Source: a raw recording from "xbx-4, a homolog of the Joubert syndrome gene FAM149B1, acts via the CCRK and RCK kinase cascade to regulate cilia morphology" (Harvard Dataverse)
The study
The authors filmed GFP-tagged XBX-4 in sensory cilia of live worms, wild type or dyf-18 mutant (DYF-18 is the worm's CCRK kinase), to make kymographs and measure particle velocities.

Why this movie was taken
It is one of many recordings of amphid, phasmid and AWA cilia. All were deposited, including those filed as not moving or discarded, so movement should not be assumed. This one shows the tail of a dyf-18 mutant at the phasmid cilia. Grey is XBX-4::GFP (488 nm), from the xbx-4 promoter (promoter and tag order inferred from the file name); dendrites and autofluorescence may also appear. Single plane, 225 frames, 0.301 s apart, 0 to 67.4 s; 512 x 512 px, 0.133 µm per pixel; no printed clock or scale bar. No stimulus is recorded; age, immobilisation and orientation are unknown. Light smoothing, fixed contrast with gamma 0.5, bright spots may clip, no bleach correction. The stack was probably motion-aligned, so shifting black edges and whole-image jumps or rotations may be artefacts.

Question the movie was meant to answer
Where is XBX-4::GFP in the phasmid cilia of a dyf-18 mutant, and do any particles move along them?

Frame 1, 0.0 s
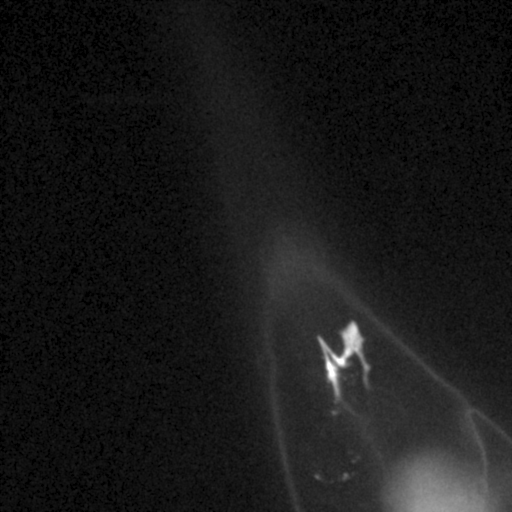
The phasmids are paired sensory organs in the worm's tail. On each side, the neurons PHA and PHB send dendrites posteriorly, and each dendrite ends in a cilium enclosed by glia. Kinesin motors normally carry intraflagellar transport (IFT) trains from ciliary base to tip, and dynein returns them. In other work, DYF-18 (CCRK) and the related kinase DYF-5 restrain cilium length and help organise this traffic. The movie asks where XBX-4::GFP, the Joubert-linked FAM149B1 homolog, sits without DYF-18, and whether it travels.

XBX-4::GFP is concentrated in the ciliary region, far above the weak signal in a dendrite running forward from one limb's base, so the protein still reaches this region in the mutant. The labelled structures look misshapen: instead of slender parallel rods they form a kinked, M-like outline about 10 µm long, with a dense swelling on one limb and a broad, sheet-like expansion on the other. This probably reflects bent or overgrown cilia with accumulated protein, although overlapping cilia in one plane could add to the shape, and I cannot assign limbs to PHA or PHB. The scattered puncta farther forward may be autofluorescent granules. A single frame cannot reveal transport; directed movement along a limb would be needed.

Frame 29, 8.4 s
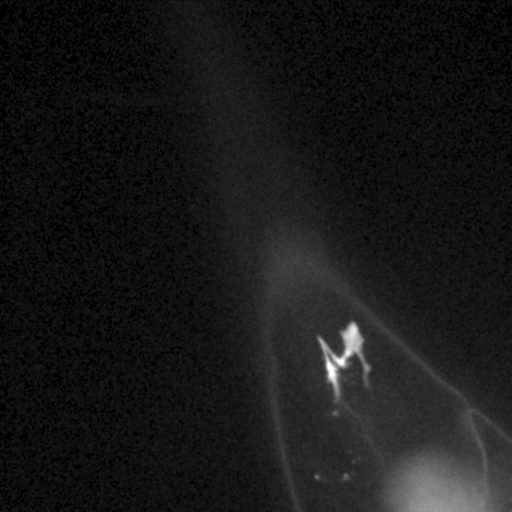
The XBX-4::GFP pools stay in place over these 8 s: the kinked outline, the dense swelling and the sheet-like expansion all keep their shape and position, and the dendrite signal remains weak. The accumulations are therefore stable on this timescale. Either much of the protein is held there, perhaps bound to the axoneme or membrane, or molecules exchange while the total stays nearly constant; fluorescence this steady cannot separate the two.

No punctum visibly advances along a limb. In wild-type cilia, trains carrying IFT-dynein move outward at roughly 0.8 µm/s in the middle segment and 1.2 to 1.3 µm/s in the distal segment, and return at 1.1 µm/s or faster [PMC3112216], so one could cross much of a limb between the moments compared here, and a faint train could be lost against such bright pools. Absence of transport is not shown by these few views.

The brighter puncta farther forward keep both their positions and nearly their brightness, as stationary granules would, with no sign of cargo heading for the cilia.

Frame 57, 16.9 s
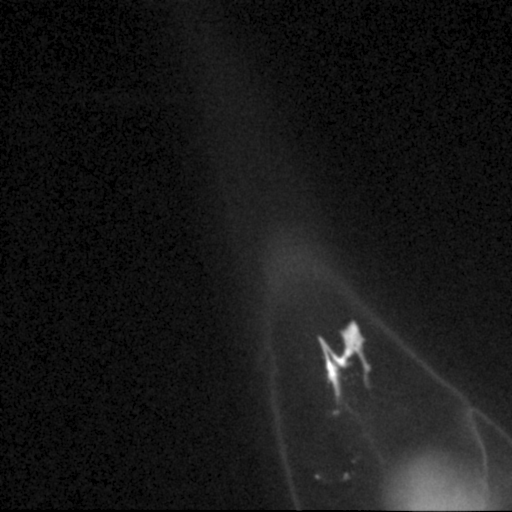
XBX-4::GFP remains held in the same ciliary pools: through 16.9 s the swelling, the sheet-like expansion and the thin limbs joining them keep their places, and no new ciliary accumulation forms. Their signal slips by about 5% in the expansion and 10% in the thinner parts without a matching gain elsewhere in the cilia, which fits bleaching better than protein moving from one pool to another. The kinked outline also keeps its shape, so it is more likely a lasting feature of these mutant cilia and their arrangement than a passing deformation.

No discrete particle can be followed along a limb, although views now only 1.2 to 1.5 s apart should catch a train moving at typical wild-type speed several times within a limb. This weakens the case for frequent, bright XBX-4 trains here, but faint or rare ones could still be hidden by the bright pools.

The dendrite stays weak, with no visible packet heading toward the cilia. The puncta farther forward also hold their positions, again fitting stationary granules better than transported cargo.

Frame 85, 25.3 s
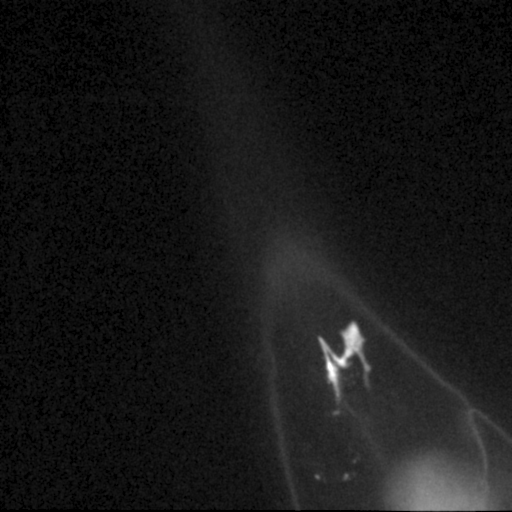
XBX-4::GFP shows no visible redistribution over these 8 s. The swelling, the sheet-like expansion and their thin connections keep their outlines to 25.3 s, and no particle can be followed along a limb. All of them continue to dim slowly, so retention with bleaching, or exchange that nearly balances, still fits; clipping could hide small changes in the brightest part of the swelling.

The arrangement of the strands is informative. The limb with the swelling and the strand leading to the expansion narrow and converge on one sharp posterior point, with a dark gap between them just in front of it. Paired wild-type phasmid cilia also overlap in their distal segments [PMC5331336], and in another dyf-18 worm of this series two swollen cilia taper side by side to a shared posterior tip. This outline is therefore probably two cilia meeting at their tips, with the swelling on the shaft of one and the expansion on the shaft of the other. Protein may be collecting there because entry outpaces dynein-driven return, or because the cilium or its membrane has widened. A single folded cilium remains possible.

The small punctum just forward of the swelling-bearing limb, near the dendrite, does not enter the cilium, though it looks slightly more elongated than before. Most of the faint dots between the limbs change little.

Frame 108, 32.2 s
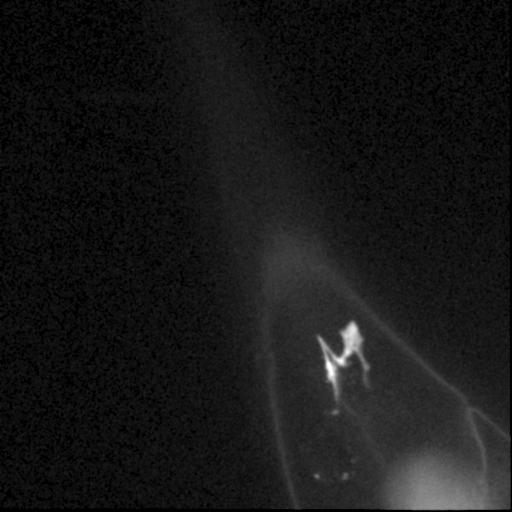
XBX-4::GFP remains in the same stationary pools to 32.2 s, with no visible filling or reshaping of the cilia, only continued slow dimming.

The thin limb running forward from the sheet-like expansion is the more telling place to look, because its weaker signal would hide a moving train less than the bright pools do. It carries a small bead partway along that stays at the same point throughout these 7 s, whereas a train at typical wild-type speed would have covered several micrometres. The bead is therefore not a train in transit. Beyond it the limb is only about half as bright, and in a wild-type tail of this series a similar bump separates the bright cilium from its weaker dendrite. The bead may thus mark this cilium's base, with the last stretch being dendrite; a local widening, a bend or a held cluster would look alike. No other particle can be followed past it, which further weakens the case for frequent, bright XBX-4 trains. Faint or rare trains, or slow exchange of single molecules, would still escape notice.

The punctum near the dendrite does not travel, and the dendrite shows no visible delivery. One of the faint dots between the limbs fades out in place.

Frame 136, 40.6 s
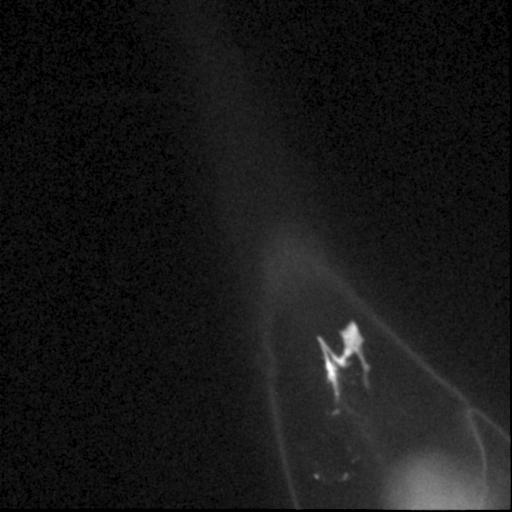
XBX-4::GFP stays in the same stationary pools to 40.6 s. The swelling, the sheet-like expansion and the bead on the thin limb all keep their places, and no particle can be followed along a limb. The cilia have now held this kinked form for 40 s, long enough for a train at 0.8 µm/s to travel about 30 µm, three times the length of the outline. The pattern has therefore lasted through a time in which normal traffic could have carried protein along the cilia and back. This favours a large held pool, though balanced slow exchange remains possible; photobleaching one pool and watching for recovery would separate them.

The amount of signal is not constant: since the start the expansion has lost about 11%, and the bend beside it, the bead and the thin limb about a quarter. Bleaching probably explains the shared fall. The unequal losses fit slight focus drift, because among the puncta farther forward one of the brightest has gained while another has faded, neither travelling. Loss of protein from the thinner parts cannot be excluded.

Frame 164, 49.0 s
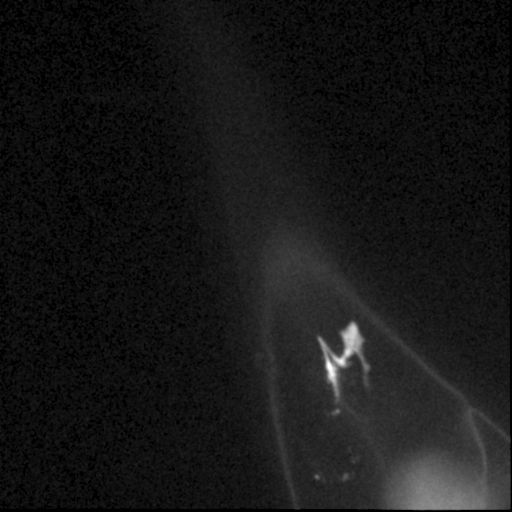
XBX-4::GFP is still held in the same ciliary pools at 49.0 s. The swelling, the sheet-like expansion and the bead on the thin limb stay where they were, and no particle can be followed along either limb or the dendrite. The case for a large held pool is unchanged, with slow balanced exchange still possible.

The punctum just forward of the swelling-bearing limb does change. It has become clearly brighter while the cilia dim, and its brightest point now lies about 0.4 µm nearer the dendrite than at the start, with the older spot still visible as a tail. It does not move on toward the cilium. Bleaching cannot brighten it, so a second neighbouring spot has probably come into focus; local build-up of XBX-4 would look the same.

The weak dendrite can be traced forward from the end of the limb with the swelling, which helps orient that limb. The swelling's brightest part lies about 4 µm posterior to this junction. If the junction marks the ciliary base, protein is accumulating within the cilium shaft rather than just outside its base. If the thin stretch between them is instead the last part of the dendrite, the swelling could be the base itself; a transition-zone marker would decide.

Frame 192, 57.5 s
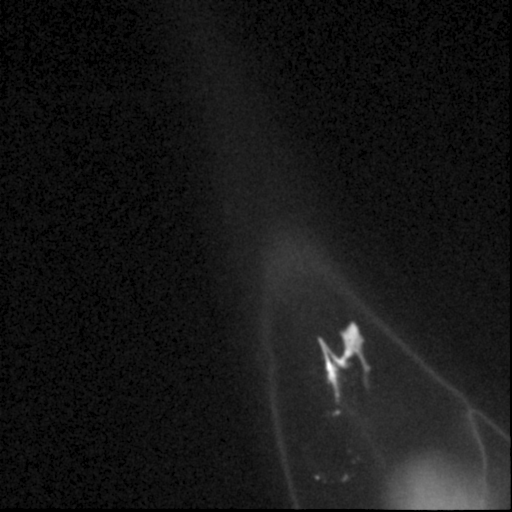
XBX-4::GFP shows no visible redistribution among the ciliary pools through 57.5 s. The swelling, the sheet-like expansion and the bead on the thin limb keep their places, and no particle can be followed along either limb. A large held pool remains the simplest reading, with slow balanced exchange or faint trains still possible.

The punctum near the dendrite is now at its brightest, roughly half again its starting contrast, yet it stays a little over 1 µm forward of the swelling-bearing limb and does not enter it. It sits slightly to the side of the dendrite's faint path, so it need not belong to that neuron. It could be a granule coming into focus, or XBX-4 held at the base of another phasmid cilium lying partly out of focus; a base marker would separate these.

The dendrite is a little fainter close to the limb, while among the dots farther forward some have dimmed and others brightened in place. Such opposite changes point to slight focus drift on top of bleaching, not to protein moving into the cilia, which show no matching gain.

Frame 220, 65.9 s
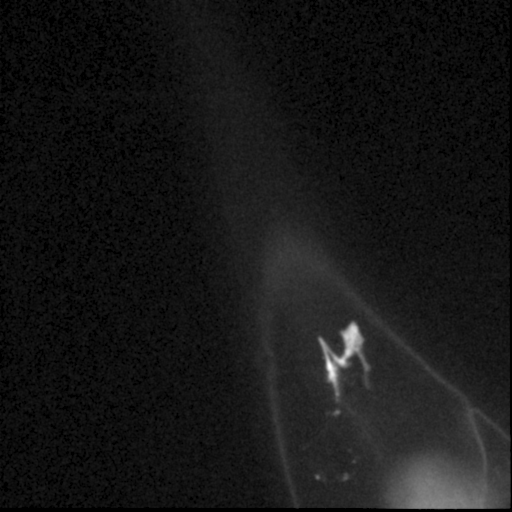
XBX-4::GFP is still held in the same ciliary pools at 65.9 s, and the swelling, the sheet-like expansion and the bead on the thin limb have not visibly shifted. No particle can be followed along either limb or the dendrite. Over nearly the whole recording, then, XBX-4 is concentrated in misshapen cilia without detectable directed movement, while its signal slowly falls, by about 17% in the expansion but about 40% at the bead and thin limb. Bleaching and focus drift probably account for this; selective loss from the thinner parts would look similar. A large held pool is the simplest reading, but faint or rare trains and balanced exchange remain possible. In two wild-type tails of this series the cilia are mostly slender and less kinked, yet no clear moving tracks were found there either, so the stillness cannot be assigned to losing DYF-18.

The thin limb's forward end fades abruptly, unlike the end of the swelling-bearing limb. Very faint strands seem to continue forward from it for about 2 µm, so it may be the dendrite end of the second cilium, with the rest of that dendrite out of focus. A distal part bent back toward the head is less likely but not excluded.

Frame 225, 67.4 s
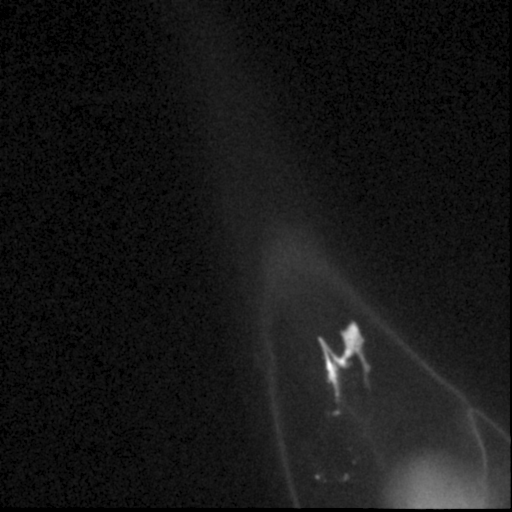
XBX-4::GFP stays in the same ciliary pools to the end of the recording at 67.4 s. The swelling, the sheet-like expansion and the bead on the thin limb all hold their positions. In the final 1.5 s, followed every 0.3 s, a train at typical wild-type speed would have moved about 1 to 2 µm, enough to recognise on the thin limb, yet no particle advances there or along the dendrite. So brief a window adds little about rare trains.

As an answer to the question, XBX-4 reaches these dyf-18 mutant cilia and concentrates in their kinked, unevenly swollen limbs, with no directed movement detected. Kymographs of the whole recording along the limbs show only stationary bands. Along the swelling-bearing and thin limbs, one-way trains as weak as 5% of the limb's typical signal, passing every 3 s, would have stood out; weaker or rarer ones could still escape. Much of the protein is probably held by the axoneme or membrane, or trapped where traffic has stalled. Wild-type tails of the same series also lack clear tracks, so the stillness is not evidence for an effect of losing DYF-18. Their slenderer cilia fit a role for DYF-18 in shape, but more worms are needed.

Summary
Phasmid neurons sense the environment through cilia in the tail. Kinesin-driven IFT normally carries material along each axoneme and dynein brings it back; in other work, loss of DYF-18 lengthens cilia, partly through changed traffic and microtubule stability [PMC9391949]. In this dyf-18 mutant, XBX-4::GFP is already concentrated at 0.0 s in a kinked, M-like ciliary structure about 10 µm long, with a dense swelling on one limb and a sheet-like expansion on the other. A much weaker dendrite runs forward from the swelling-bearing limb. At 16.9, 40.6, 57.5 and 67.4 s the same pools, connecting strands and bead on the thin limb remain in place, and no particle can be followed along them. The signal does fall slowly, by about 17% in the expansion and about 40% at the bead and thin limb by 65.9 s, with no matching gain within the cilia. Bleaching with slight focus drift explains this better than transport from pool to pool, though some loss from the thinner parts cannot be excluded. One punctum forward of the cilia brightens without entering them. Much of the protein is probably held on the axoneme or membrane, or trapped where traffic has stalled, although nearly balanced exchange would look the same.

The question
The movie answers this partly. Location is clear: from 0.0 to 67.4 s, XBX-4::GFP lies mainly in the misshapen ciliary structure, uneven along its length, with little in the dendrite. Which limb belongs to PHA or PHB, and exactly where each base lies, stays unresolved. For movement, I detect no directed particles. Kymographs along the limbs show only stationary bands; on the swelling-bearing and thin limbs, one-way trains at 5% of the limb's typical signal every 3 s would have been detected. A weak bias toward the tip on the short strand near the shared tip comes without any visible track and is not convincing. Weaker or rarer trains could remain hidden. Two wild-type tails of the same series show mostly slender cilia but no clear tracks either, so the stillness cannot be attributed to losing DYF-18. The shape difference fits such a cause, from few worms.

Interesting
1. The swelling-bearing limb, about 9 µm long, and a second strand converge at one sharp posterior point; the second runs through the expansion to the bead, about 11 to 17 µm depending on the path through the expansion. This is probably two cilia meeting at their tips, as paired phasmid cilia overlap distally in wild type [PMC5331336] and as two swollen cilia do in another dyf-18 worm. Confidence is moderate; one folded cilium remains possible. A z-stack with transition-zone and axoneme markers, or electron microscopy, would decide.

2. XBX-4 fills an expansion about 2 to 2.5 µm wide, whereas well-focused wild-type shafts appear about 0.6 to 0.9 µm wide. The ciliary membrane may have widened, several axonemes may splay, or the cilium may fold there. Confidence is high in the width, low in its cause. Membrane and tubulin markers would separate these, and photobleaching would test whether the protein is held.

3. The punctum just forward of the swelling-bearing limb elongates from about 14 s and brightens, mostly after 40 s, to roughly half above its starting contrast near 57 s, while the dendrite fades. Its brightest point shifts about 0.4 µm toward the dendrite. Bleaching cannot do this. Other puncta brighten or fade in place, so focus drift revealing a second spot is most likely, but XBX-4 gathering at another ciliary base is possible; confidence is low. A base marker, a z-stack and a worm without GFP would test this.

